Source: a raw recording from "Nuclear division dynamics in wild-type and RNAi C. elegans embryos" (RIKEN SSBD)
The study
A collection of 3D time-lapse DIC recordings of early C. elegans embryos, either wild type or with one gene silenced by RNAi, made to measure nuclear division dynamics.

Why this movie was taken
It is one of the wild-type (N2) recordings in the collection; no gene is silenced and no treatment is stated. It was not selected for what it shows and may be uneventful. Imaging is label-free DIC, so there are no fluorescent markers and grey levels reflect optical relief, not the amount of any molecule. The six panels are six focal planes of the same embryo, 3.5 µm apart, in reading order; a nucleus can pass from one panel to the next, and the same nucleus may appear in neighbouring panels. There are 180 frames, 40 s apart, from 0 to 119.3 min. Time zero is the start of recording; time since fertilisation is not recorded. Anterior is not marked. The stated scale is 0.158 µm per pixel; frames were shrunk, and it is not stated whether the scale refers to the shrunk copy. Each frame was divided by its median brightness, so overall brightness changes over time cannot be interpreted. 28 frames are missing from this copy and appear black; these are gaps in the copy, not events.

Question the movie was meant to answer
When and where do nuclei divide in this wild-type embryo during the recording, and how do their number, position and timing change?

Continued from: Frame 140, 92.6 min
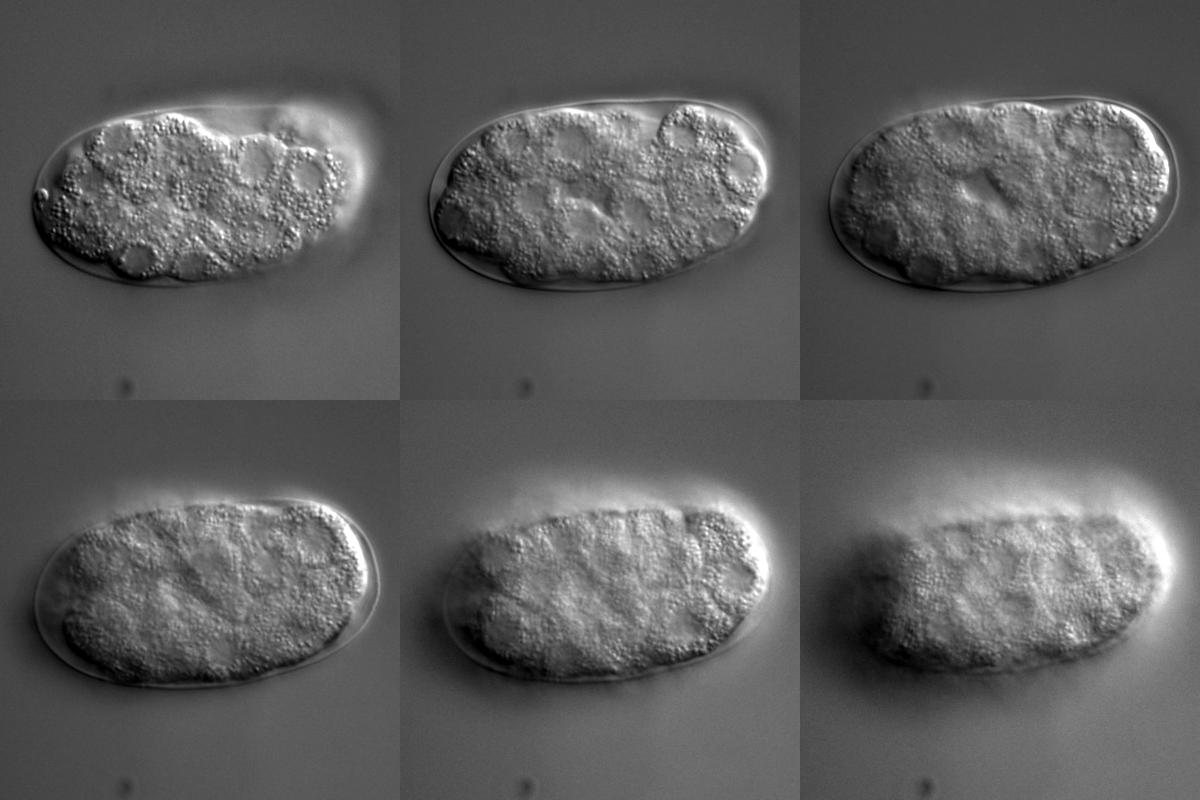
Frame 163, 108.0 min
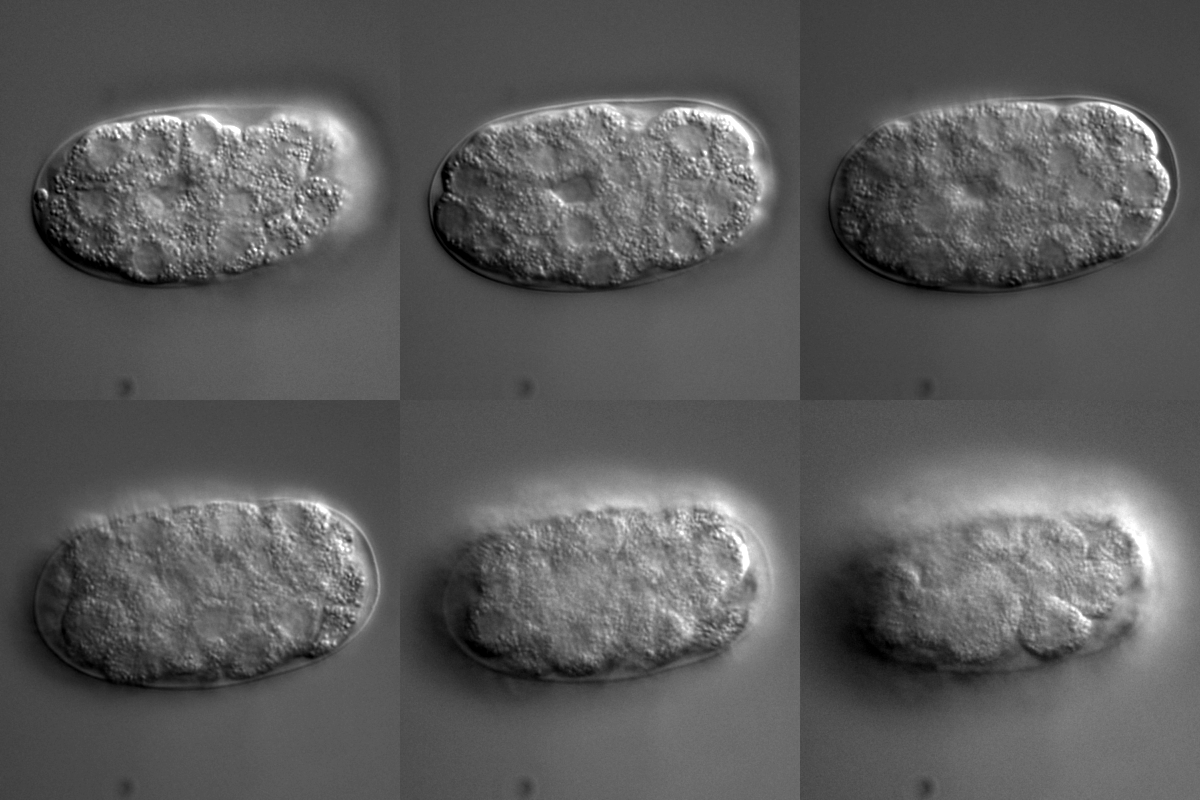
The embryo has spent most of this interval in interphase, and its deepest cells are now entering a new wave of mitosis, probably the sixth AB round. Round nuclei were clear in several planes from 98.0 to 105.3 min. By 108.0 min the smooth deep layer had broken into bulging, sharply bordered cells, most strikingly along the dorsal flank, consistent with mitotic rounding as cortical tension rises. A large posterior nucleus, crisp one plane shallower at 105.3 min, has also become indistinct. Anterior and central nuclei in the two shallowest planes remain intact, so deep cells again appear to lead. This cycle took roughly 25 min for them, perhaps slightly longer than the last; completed divisions cannot yet be counted.

In the shallowest plane, posterior cells have largely filled the former ventral notch, mainly between 102.6 and 105.3 min. That is compatible with neighbours finishing their cover over the E cells, but the sealing itself is not resolved, and the notch persists one plane deeper, beside a granular ventral-posterior cell with an intact nucleus, probably P4 or D. The probable blastocoel remains open.

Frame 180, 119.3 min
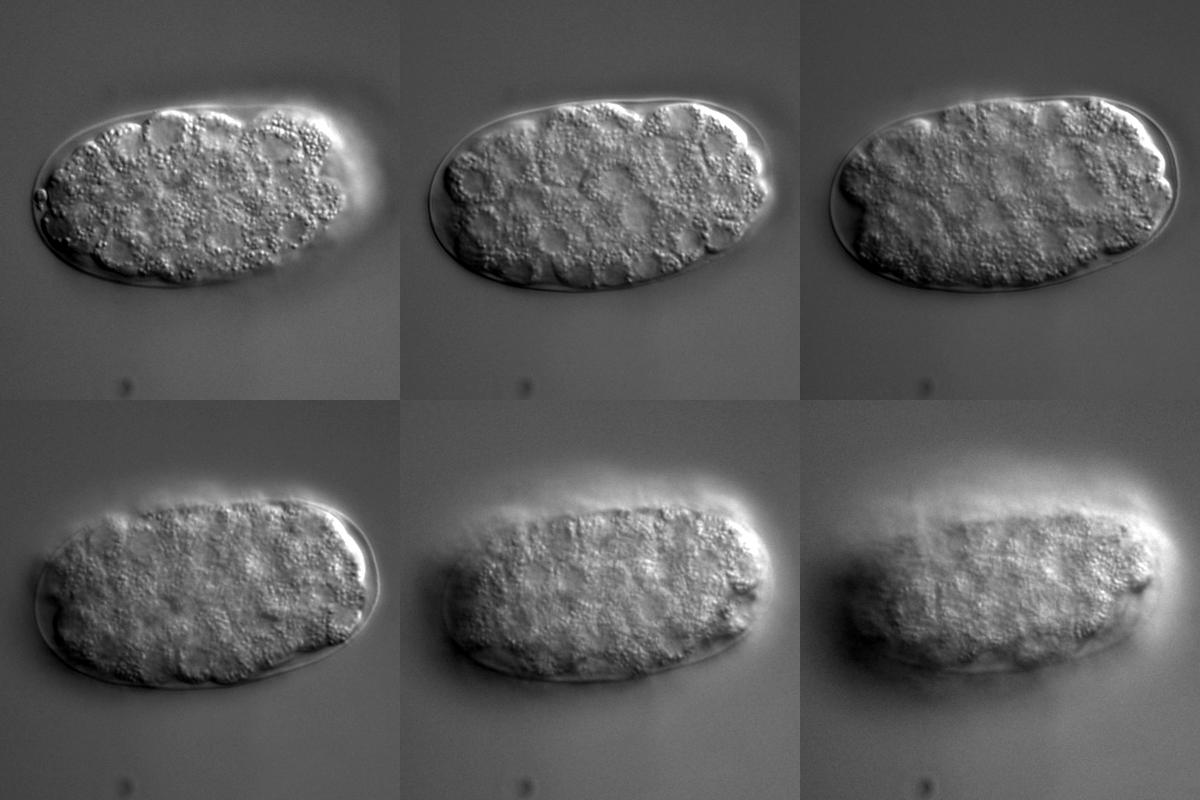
The AB lineage has passed through most of its sixth division round, probably taking the embryo from the mid-40s toward 80-90 cells, a total I infer rather than count. The deep cells led: they were still rounded at 112.0 min and had flattened together by 115.3 min. Many anterior and central nuclei in the shallower planes disappeared between 108.0 and 112.0 min, and small rounded cells bulged from the dorsal flank at 112.0-113.3 min. Small nuclei have since emerged in the middle planes, consistent with envelope reassembly. This cycle took about 25-27 min for the shallower cells, so lengthening continues without cell growth.

Nuclei beside the ventral notch and in the granular ventral-posterior cell remain visible through the last frames, so these cells have not visibly divided with AB. The granular cell is probably P4, the germline precursor, or D; in wild type P4 is among the slowest-dividing cells at this stage.

The probable blastocoel closed by 112.0 min, probably squeezed by rounding cells. A notch remains on the ventral side, so although the E cells had moved inside, closure of the surface over them remains unproven as the recording ends.

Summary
The zygote converts one asymmetric cell into lineages with different clocks, using polarity, spindle placement and cell contacts inside a fixed eggshell. The pronuclei met at 0 min and had centred and rotated by 2.7 min, and unequal cytokinesis at 5.3–8.0 min made a larger AB and smaller P1. AB divided by 20.7 min and P1 by 21.3 min. AB's spindle skewed within 40 s at about 18.7 min, placing ABp dorsally. The four cells then compacted. ABa and ABp divided at 30–32.7 min, EMS by 36.0 min and P2 by 38.7 min, making eight cells. AB cells then divided in near-synchronous waves at about 44–48, 60–64, 80–88 and 108–115 min. The other lineages followed apart: MS and E at about 50–53 min, C at 54–56 min and P3 at 62–63 min, then probable MS daughters at about 69–72 min, a C daughter at 76–78 min and the E daughters at 89–91 min. The E daughters moved inward from the ventral side from about 65 min on, the start of gastrulation. Total volume stayed limited by the shell, so cells became smaller. The embryo probably reached 80–90 cells, an inferred number. In other work, PAR polarity and unequal cell-cycle regulators such as PLK-1 explain the early AB–P1 lag (PMC7859328); no molecule was visible here.

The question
The movie answers well to about 28 cells, then progressively less well. Nuclear outlines and furrows show division order AB, P1; then ABa/ABp, EMS, P2 (frames at 18.0–21.3 and 30.0–38.7 min); then the AB granddaughters, MS, E, C, the next AB round and P3 (44–63 min). The 24.7 min frame shows four interphase nuclei, with P2's smaller and deeper. The AB–P1 lag was about 1.3–2 min; P2 later trailed the AB daughters by about 7 min. Successive AB intervals were roughly 12, 14, 16, 21–24 and 25–27 min, while MS took about 19–20 min, C about 22 min and the E daughters about 38–40 min. Cell names after eight cells rest on position and tracking, and late counts, identities and positions remain uncertain because nuclei blur at depth and cells overlap.

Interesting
1. Deep cells led the AB waves at about 80 and 108 min. The lead may be inherited within one AB sublineage or reflect cell size. Confidence is moderate to low, because rounding is easier to see than nuclei at depth. Histone and membrane reporters with lineage tracing would compare timing and volume.

2. A probable blastocoel was open at 81.3 min, shrank during AB divisions, reopened, and had closed by 112.0 min during the next wave. Mitotic rounding may squeeze it. Confidence is moderate for the changes, low for the cause. Membrane imaging with a fluid-phase dye, while delaying mitosis acutely, would test this.

3. The large nuclei of the two E daughters, followed from E's division, moved inward from the ventral side from about 65 to 88 min, Ea's by nearly a third of the egg's width, as that flank sank and a notch formed beside the probable P4 and D cells; both then lost their envelopes near the centre. This fits Ea/Ep ingression at the 26-cell stage (PMC3583717) and a cycle lengthened by a G2 phase (PMC9641140). Confidence is moderate to high for the movement and identity, low for the force. An end-1 reporter with labelled myosin would confirm the cells and show whether their apices constrict.

